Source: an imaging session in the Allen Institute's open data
# When a running mouse stops to drink, its visual cortex goes quiet

This mouse ran through 84% of an hour-long visual task, at a median of 32 cm/s. Each time it reported a change of picture, it braked, drank for about three and a half seconds and sprinted off again. The upper layers of its primary visual cortex followed that cycle. A few cells fired a burst at the new picture. The population then fell to about a quarter of its usual rate, although the picture kept flashing. When the mouse set off, the responses came back.

The hush looks like adaptation, the fading of a response to a repeated stimulus. Much of it is not, because it was far shallower when the mouse missed the change and kept running. The misses held a second surprise: the cells had usually registered those changes, though with a weaker burst.

## The circuit and the experiment

Excitatory neurons in layer 2/3 of primary visual cortex receive visual input largely through layer 4 and pass their output to higher visual areas. They are known to fire sparsely, under the control of local inhibitory neurons that are themselves sensitive to movement and arousal.

Here 284 excitatory cells were imaged 175 µm deep, in a patch about 350 by 400 µm, in a 108-day-old male mouse held by the head on a running disc. They carried the calcium indicator GCaMP6f. Signals are given as percentage rises in fluorescence, after removing the glow of the surrounding axons and dendrites (the neuropil), or as discrete calcium events. Such imaging misses most single spikes (Huang et al., 2021, PMC8060029), so an event probably means a short burst, and a quiet cell may still be firing.

One of eight natural images flashed for 250 ms every 750 ms, with grey in between. The mouse earned water by licking when the image changed, and it knew these images from ten earlier sessions. It caught 160 of 203 changes, with a median delay of 0.43 s. A few flashes were omitted. Five minutes of grey screen preceded and followed the task, and ten showings of a 30-second film ended the session. All measurements below come from this one session.

## 1. A change recruits a handful of cells, which adapt and recover slowly

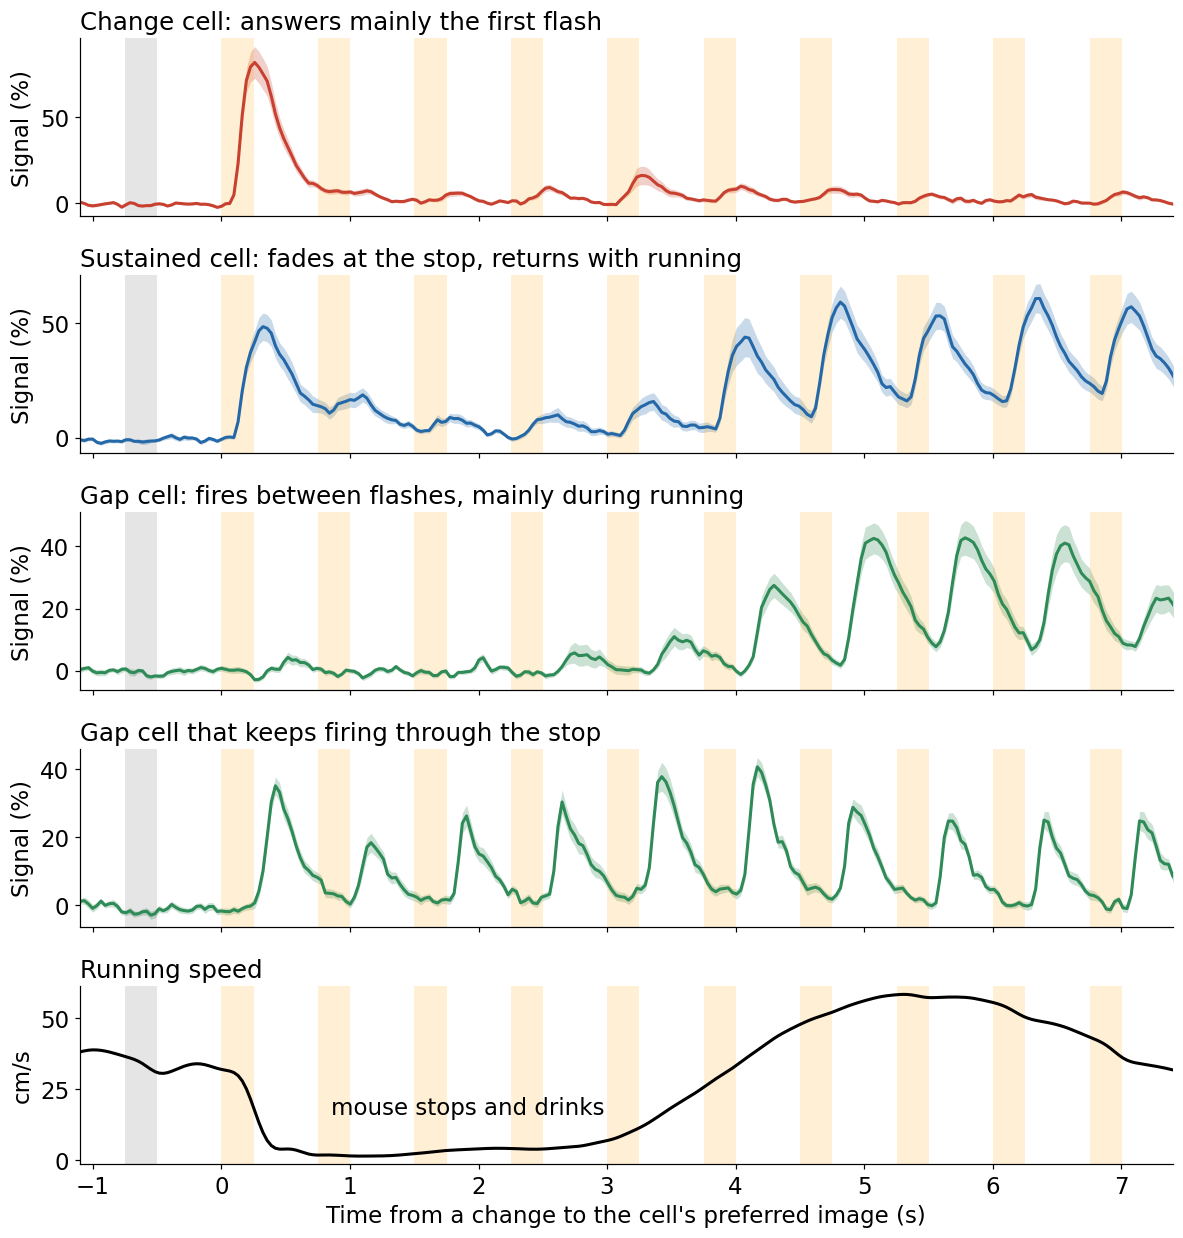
The figure shows four cells, each averaged over about 25 rewarded changes to its preferred image. Orange bars mark flashes of that image, and the grey bar the previous one. The cells are clear examples from a continuous range.

Only 61 cells (21%) responded selectively to an image with an average rise of at least 3%. Of the 53 that answered the first flash of a new image, 43 did so for just one of the eight. Each image had between 5 and 13 such cells. Only 32 cells went on responding at that level through the repeats. The median cell produced one event every two minutes, and 20 cells supplied half of all activity in the task.

A late repeat, seen while running, drew events from 1.8 cells on average. A change drew them from 7.9 cells, with 4.6 times the summed activity. This burst began about 70 ms after the image appeared and peaked at 130 ms, before the mouse began to brake at about 150 ms. It needed neither lick nor reward, since missed changes still produced three times the activity of repeats of the same images.

The cells recovered from repetition both quickly and slowly. Their response to a late repeat was 34% of their response to a first flash. One omitted flash, which lengthened the grey pause from 0.5 to 1.25 s, restored it to 60%. Yet an image that returned within 40 s evoked about 30% less than one that had been away for over 100 s. This slow trend had the same sign for all eight images and held in both halves of the session, although the 12 quickest returns did not fit it.

A likely mechanism is depression of the synapses that each image uses, so that a new image arrives through rested ones. A model built on this idea reproduces neural adaptation and some of the mice's errors in this task (Hu et al., 2021, PMC8480767). The slow recovery here suggests a second trace, lasting up to a minute or so.

## 2. Stopping to drink more than halves the visual response

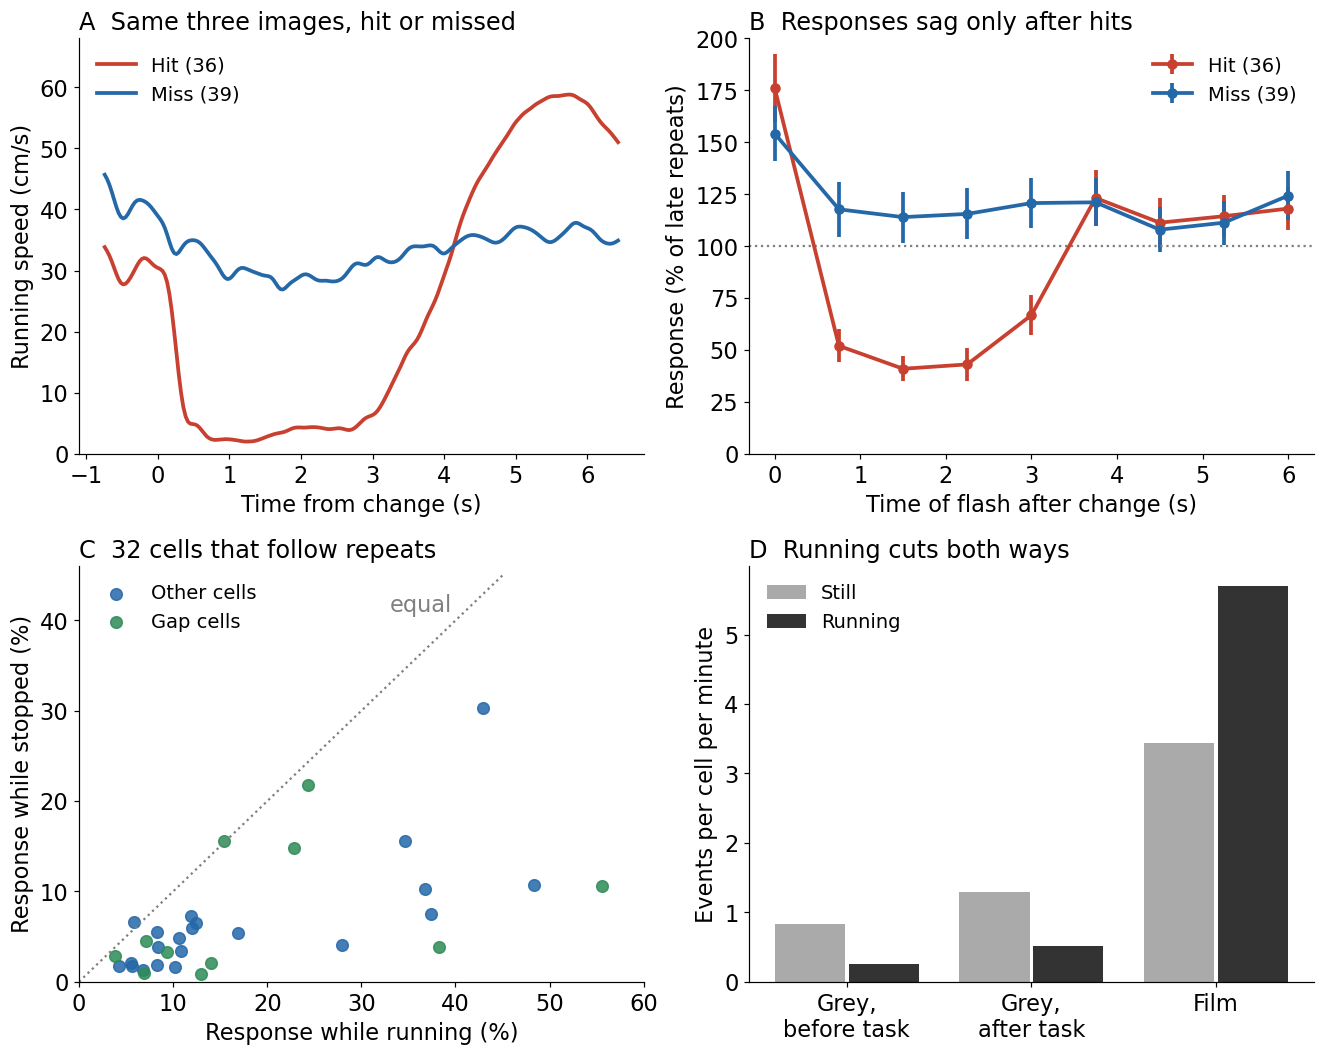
Three images were missed often enough to compare the same visual sequence with and without a stop (panels A and B). After a miss, the ten or so cells that followed repeats of those images answered the next three flashes at 114–118% of their late-repeat level. After a hit, they answered at 41–52%. They had fully recovered by 3.75 s, when the mouse was running again. In these cells, the deep early sag belonged to the animal's behaviour and not to repetition.

The whole population shared the hush. Between 0.5 and 2.25 s after a hit, cells averaged 0.25 events per minute, against 0.95 during ordinary running. For the three often-missed images, the rates were 0.31 after hits, 0.59 after misses and about 0.8 during ordinary running.

Of the 32 cells that followed repeats, 26 were significantly weaker when the mouse was stopped, and none was significantly stronger (panel C). The median cell kept 36% of its running response, but some kept a tenth and others all of it. Once the mouse was under way, sprinting above 50 cm/s added only 8% to the median response at 20–35 cm/s, although a few strong cells gained about 50%. For the typical cell, running acted more like a switch than a dial.

Licking alone is unlikely to explain the loss, because responses were near normal when the mouse was still licking as it sped off again. Nor does the loss require a reward. Responses were roughly halved when the mouse braked for a mistaken lick, and when it stood still long after a change. The eye barely moved during the hush. The pupil still had 99% of its area one second after the change and shrank by 12% only later, although the pupil is a slow gauge of arousal. Braking shifted the brain sideways by under 4 µm on average. A slip out of focus is an unlikely cause, since the diffuse neuropil dimmed too and some cells carried on undiminished.

Locomotion is known to amplify visual responses in this area. The probable mechanism here is the sudden withdrawal of that amplification, leaving cells near threshold unable to fire. Because this mouse ran by default and usually licked when it stood still, the effects of stopping and drinking cannot be fully separated.

## 3. Running quiets the cells when there is nothing to see

Running did not simply excite the circuit (panel D above). On the grey screen after the task, cells produced 1.29 events per minute while the mouse was still and 0.51 while it ran. Most of the running came early, but the later bouts also halved the rate. Of 52 cells active enough to compare, 34 at least halved their rate during running, and 9 at least doubled it. The grey period before the task agreed, although it held only 17 s of stillness.

Minutes later, during the film, the sign reversed. For the same film frames, running raised the rate from 3.4 to 5.7 events per minute. Of 134 film-driven cells that could be compared, 76 at least doubled their best response during running, while 20 at least halved it. The opposite population effects on grey and on film both exceeded what shifted running records gave by chance.

Running therefore raised evoked firing and lowered background firing. The image on a repeated flash could be identified from the population 97% of the time during running and 77% of the time during stops. Stillness itself was not silent: in the few long pauses during the task, overall activity rose to 1.6 events per minute while image responses stayed weak. The general hush was peculiar to the first seconds after braking to lick.

Other work shows that the effect of running depends on visual context, with excitatory cells largely unresponsive to it in darkness (Pakan et al., 2016, PMC5030095). Here it was suppressive on grey. One plausible explanation is that running steadies the membrane potential, removing the slow swings that cause spontaneous bursts while letting visual input through. Pupil size rose with running in these periods, so arousal could be the true cause.

## 4. Some of the busiest cells fire after the picture has gone

Eleven of the 32 cells that followed repeats rose most steeply in the grey gap, 0.3 to 0.6 s after flash onset. They included the most active and third most active cells of the task, which together supplied 13% of all its activity.

The grey screen was always the same, yet these two cells reported what had preceded it. Their signals stood at 61% and 37% in the gaps after their own images, and averaged below 1% after other images.

Both were almost silent after the first flash of their image and came to life only several flashes later, as the third trace in the first figure shows for one of them. This resembles a response that builds with repetition. But the mouse caught every change to those two images, so it was always braking during the first gap. When it braked for a mistaken lick in the middle of a sequence, the two signals dropped at once, from 61% to 25% and from 37% to 5%. A behavioural gate is the simpler account. The gate is selective, because another gap cell, shown in the fourth trace, fired through the stops.

The two cells did not seem to be anticipating the next flash. When a flash was omitted, one stayed silent and the other's signal sank. They may be rebounding from image-specific inhibition, or responding to the local change in brightness as a picture gives way to grey. Late, stimulus-selective responses to brief flashes are known in this area (Funayama et al., 2015, PMC4537103). Whether the mouse uses them to bridge the gap is unknown.

## 5. The cells register most changes that the mouse misses

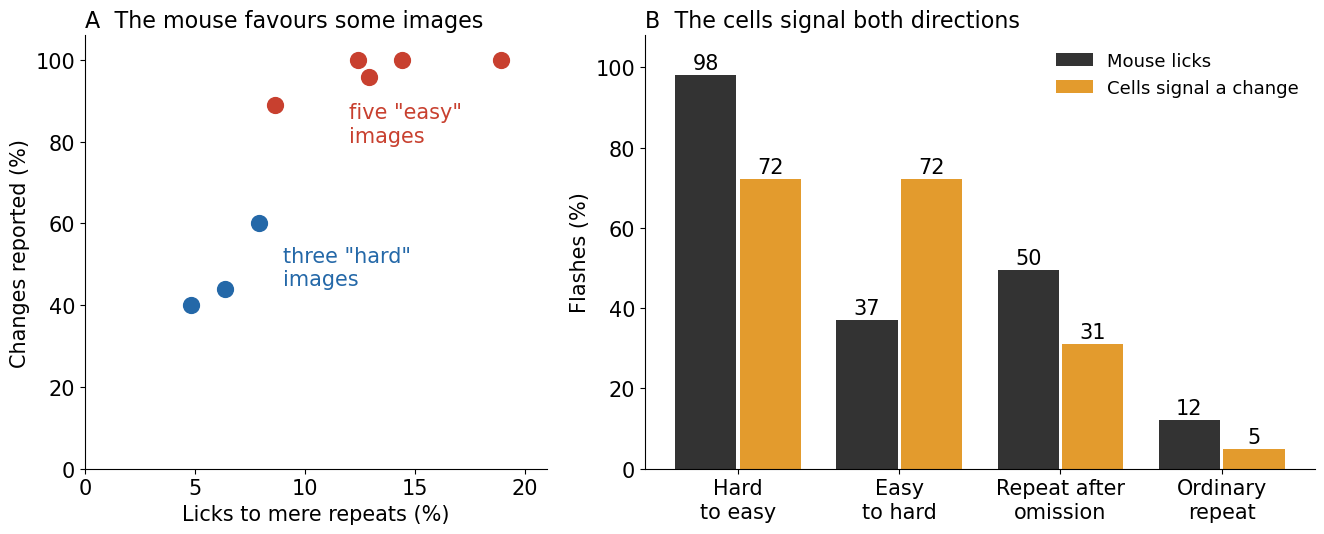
By the mouse's own scores, five images were "easy" (97% of changes to them reported) and three were "hard" (48%). Direction mattered greatly: it caught 53 of 54 changes from hard to easy, but only 20 of 54 from easy to hard. Such asymmetries are known in this task (Hu et al., 2021). The same preference appeared when nothing changed, as the mouse licked at 14% of repeats of easy images and 6% of repeats of hard ones (panel A). Across the eight images, hits and false alarms had a rank correlation of 0.93.

The cells' pattern of activity gave little reason for this bias (panel B). Their first quarter-second signalled 72% of changes in each direction, judged on held-out trials at a threshold that only 5% of repeats crossed. They signalled 70% of the misses. On 42 of the 43 misses, they also identified the new image correctly. False alarms, in turn, were not preceded by false change signals: only 4% crossed the threshold.

Missed changes were nevertheless weaker in the cortex. Among the hard images, the change pattern was clearer on hits than on misses, and activity in roughly the first 150 ms was 1.5 times greater (p = 0.02). The summed burst was also 1.45 times larger for changes from hard to easy than for the reverse. Summed activity alone, with the same 5% allowance for repeats, signalled 66% of all hits but only 26% of misses. The mouse's state differed as well. Before misses it was running faster (38 against 30 cm/s) and had licked more recently.

The information needed to catch most of the missed changes was thus present in this small patch. My guess is that downstream circuits use something cruder, such as total activity, combined with a readiness to lick that depends on the image and on the time since the last lick.

## 6. An omission evokes almost nothing, but the next flash resembles a change

No cell's average signal rose by more than 3% across the 164 omissions. Only one cell produced events clearly more often than it did on repeats, and on just 14 of the omissions. Population activity stayed at or below its level between flashes. This contrasts with VIP inhibitory neurons, which are known to ramp up during omissions of familiar images (Garrett et al., 2020, PMC7043888).

The flash after an omission evoked twice the activity of an ordinary repeat, and 31% of these flashes crossed the threshold for a change. The mouse made a similar error. It licked at 3% of omissions but at 50% of the flashes that followed. Partial recovery from adaptation would explain both, since a rested pathway makes an old image look new. However, the flashes that drew licks carried no stronger change signal here than those that did not, so this patch erred in the same direction as the mouse without predicting its individual errors.

## 7. Eight well-chosen cells are worth about a hundred random ones

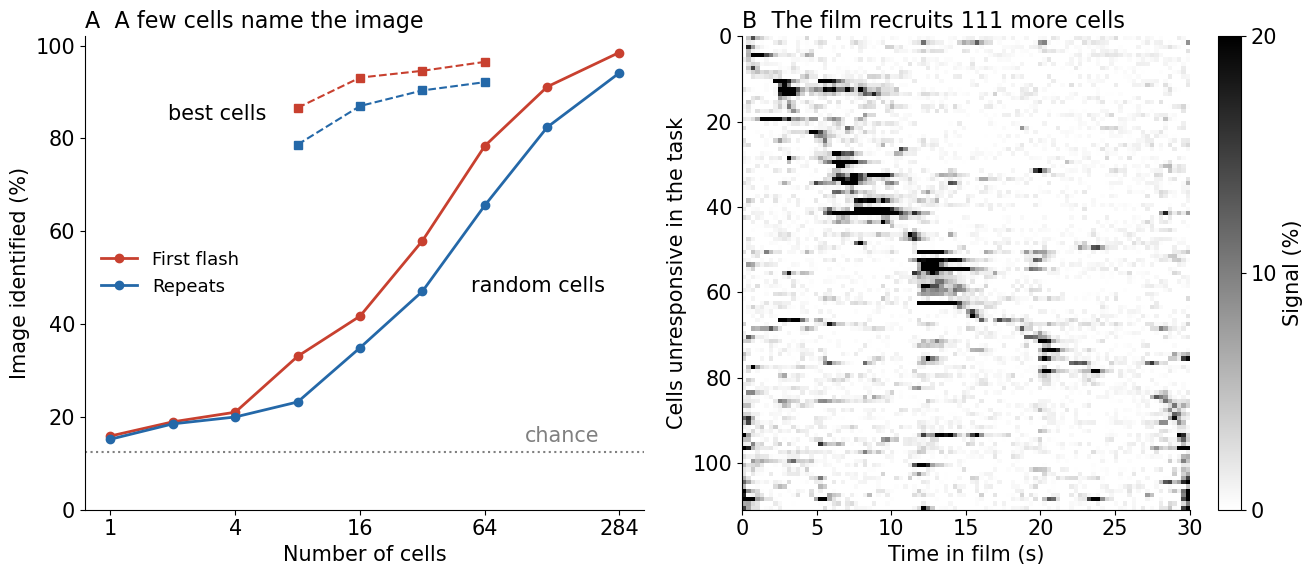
On held-out trials, the whole population identified the image on 98% of first flashes and 94% of repeats, where chance is 12.5% (panel A). For first flashes, 32 random cells gave 58%, 64 gave 78% and 128 gave 91%. Just eight cells, chosen on separate trials as the best for each image, gave 87%. With the top 32 removed, the rest still reached 90%, but only 58% from their discrete events. Faint responses or leftover neuropil signal may account for the difference, as the neuropil alone identified about 85% of first flashes.

Telling a change from a repeat took more cells. A change outranked a repeat 66% of the time with 32 random cells and 93% with all of them, against 50% by chance. Running could be told from stopping with 73% accuracy by 32 cells and 87% by all, or 74% using only their discrete events, which are less affected by brain movement. An impending false alarm could hardly be predicted from the early response.

These numbers follow from narrow tuning. A small random sample often contains no strong cell for the image on the screen. Other work likewise finds natural images carried by a few highly responsive neurons (Yoshida and Ohki, 2020, PMC7018721).

## 8. Many quiet cells were waiting for a different picture

The film drove 138 cells reliably, including 111 that had no clear image response in the task. Panel B above shows those 111, ordered by their peak in half of the showings and displayed for the other half. Most answered one brief passage. The mean event rate was four times that of the task, 4.3 against 1.05 per minute. Slow drift does not explain this, since the rate on the grey screen just before was 0.96. Task-responsive cells were no more likely than the others to respond to the film (44% against 50%).

The film offered many more pictures to narrowly tuned cells, which probably explains much of its reach. It also moved, and images as familiar as those of the task are known to recruit fewer cells than novel ones (Garrett et al., 2020). This session cannot separate these causes, especially as the mouse stood still for two thirds of the film.

That left 112 cells (39%) with no clear response to anything shown. They were no noisier than the rest, and 92% produced at least one rise above 30%, although cells that never lit up would probably not have been detected at all. Their median event rate rose sixfold during the film. If responses of any size count, over 90% of all cells responded, though the faintest responses may come from neuropil. Most of the quiet cells were probably visual neurons whose preferred stimulus never appeared.

## How far this goes

This is one plane in one mouse, and no inhibitory cell or synapse was observed, so the mechanisms are inferences. At least four of the "cells", including one gap cell, look like dendrites crossing the plane and gave unusually long, flat-topped events.

The firmest result is that the same flash, at the same place in a sequence, drew less than half the response after the mouse had stopped for its reward. In an animal that runs this much, the fading of responses after a change reflects both what the cortex has just seen and what the mouse has just done.

